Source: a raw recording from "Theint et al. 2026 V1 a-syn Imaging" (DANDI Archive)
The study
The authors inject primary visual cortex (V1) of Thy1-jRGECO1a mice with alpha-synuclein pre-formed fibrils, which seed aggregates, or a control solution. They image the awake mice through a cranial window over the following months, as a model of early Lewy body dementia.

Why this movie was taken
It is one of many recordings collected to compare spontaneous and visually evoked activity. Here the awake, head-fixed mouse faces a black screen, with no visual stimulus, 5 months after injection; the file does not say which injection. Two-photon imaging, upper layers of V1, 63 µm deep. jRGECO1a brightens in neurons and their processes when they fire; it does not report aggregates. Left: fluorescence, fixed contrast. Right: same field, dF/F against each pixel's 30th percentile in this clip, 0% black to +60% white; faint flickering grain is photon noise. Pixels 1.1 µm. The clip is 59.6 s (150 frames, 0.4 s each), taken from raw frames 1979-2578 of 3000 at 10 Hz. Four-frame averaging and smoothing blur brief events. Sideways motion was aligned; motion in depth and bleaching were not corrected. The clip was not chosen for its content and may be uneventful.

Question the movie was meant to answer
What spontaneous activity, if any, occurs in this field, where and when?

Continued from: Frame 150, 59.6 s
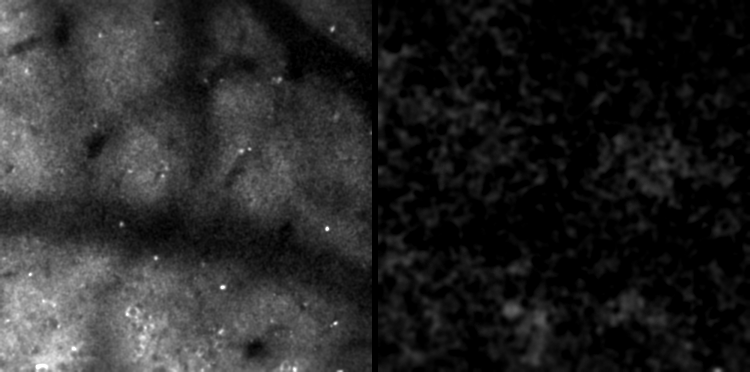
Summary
Layer 1 of V1 is mostly neuropil, where the apical tufts of pyramidal neurons meet long-range and local axons. Spikes or dendritic calcium entry there should brighten jRGECO1a, as a shared haze if many fine processes act together or as a spot, line or ring if one compartment does.

Small sites fired one at a time throughout the clip, on a weak shared background. Some fifty local transients rose within about one 0.4 s step and faded over the next second, and several sites fired repeatedly. A spot at the large vessel's lower margin peaked at 9.6, 30.0, 38.4 (about 80%, the strongest), 48.0 and 57.6 s. Small rings about 10 µm across brightened as a whole, one at 0.8, 11.2 and 38.4 s, another at 28.8 and 40.4 s. The largest shared event, at 9.6 s, reached 16-20% below the vessel with branching lines and compact spots inside it; a second rise followed at 10.8 s above the vessel. Weaker shared rises recurred every few seconds, and the lowest level came at 53.2-54.4 s.

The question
The movie shows sparse, brief, local spontaneous activity and probably weak shared activity. The local events are the firmer result. They rise faster than they decay, with a time course like that of active cell bodies in a 200 µm recording from the same mouse, and rings brighten while adjacent structures stay the same. The shared rises are less certain. Their decay is compatible with the 110-180 ms half-decay reported in Thy1-jRGECO1a mice (PMC6181368), and the 9.6-11.2 s and 22.8-24.4 s episodes are the best examples. Steady puncta and dark vessel profiles show no consistent depth shift at these times, but axial shifts of microns occur in awake mice and affect small structures most (PMC7318612), so small movements could add to individual events. The tissue is also slightly brighter in the first 11 s, as bleaching or slow drift would leave it. Averaging hides brief, weak events. One mouse with unstated injection says nothing about synuclein's effect.

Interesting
Small ring-shaped profiles cluster below the vessel and brighten around their whole outline. Calcium changes in them are likely; their identity is less certain. Small cell bodies with indicator-poor nuclei fit best, but swollen neurites or indicator around vacuoles could look alike. A z-stack, followed by neuronal, neurite-swelling and lysosomal staining of the same site, would distinguish these; comparison with control mice would test any link to pathology.

The shared rises could be arousal- or movement-related input to layer 1, with brain motion as a smaller contribution. Confidence in a neural origin is moderate, in an arousal link low. Simultaneous pupil and running records, a calcium-insensitive reference fluorophore and fast volumetric imaging would separate these.

A curved band at 48.4-50.8 s followed dim strips below the large vessel and, slightly later, across and above it. A smaller vessel whose shadow lightened, by narrowing or lower absorption, fits its width and course best; confidence is moderate, because nearby processes could contribute. Labelling plasma and measuring vessel diameter alongside jRGECO1a would test it.

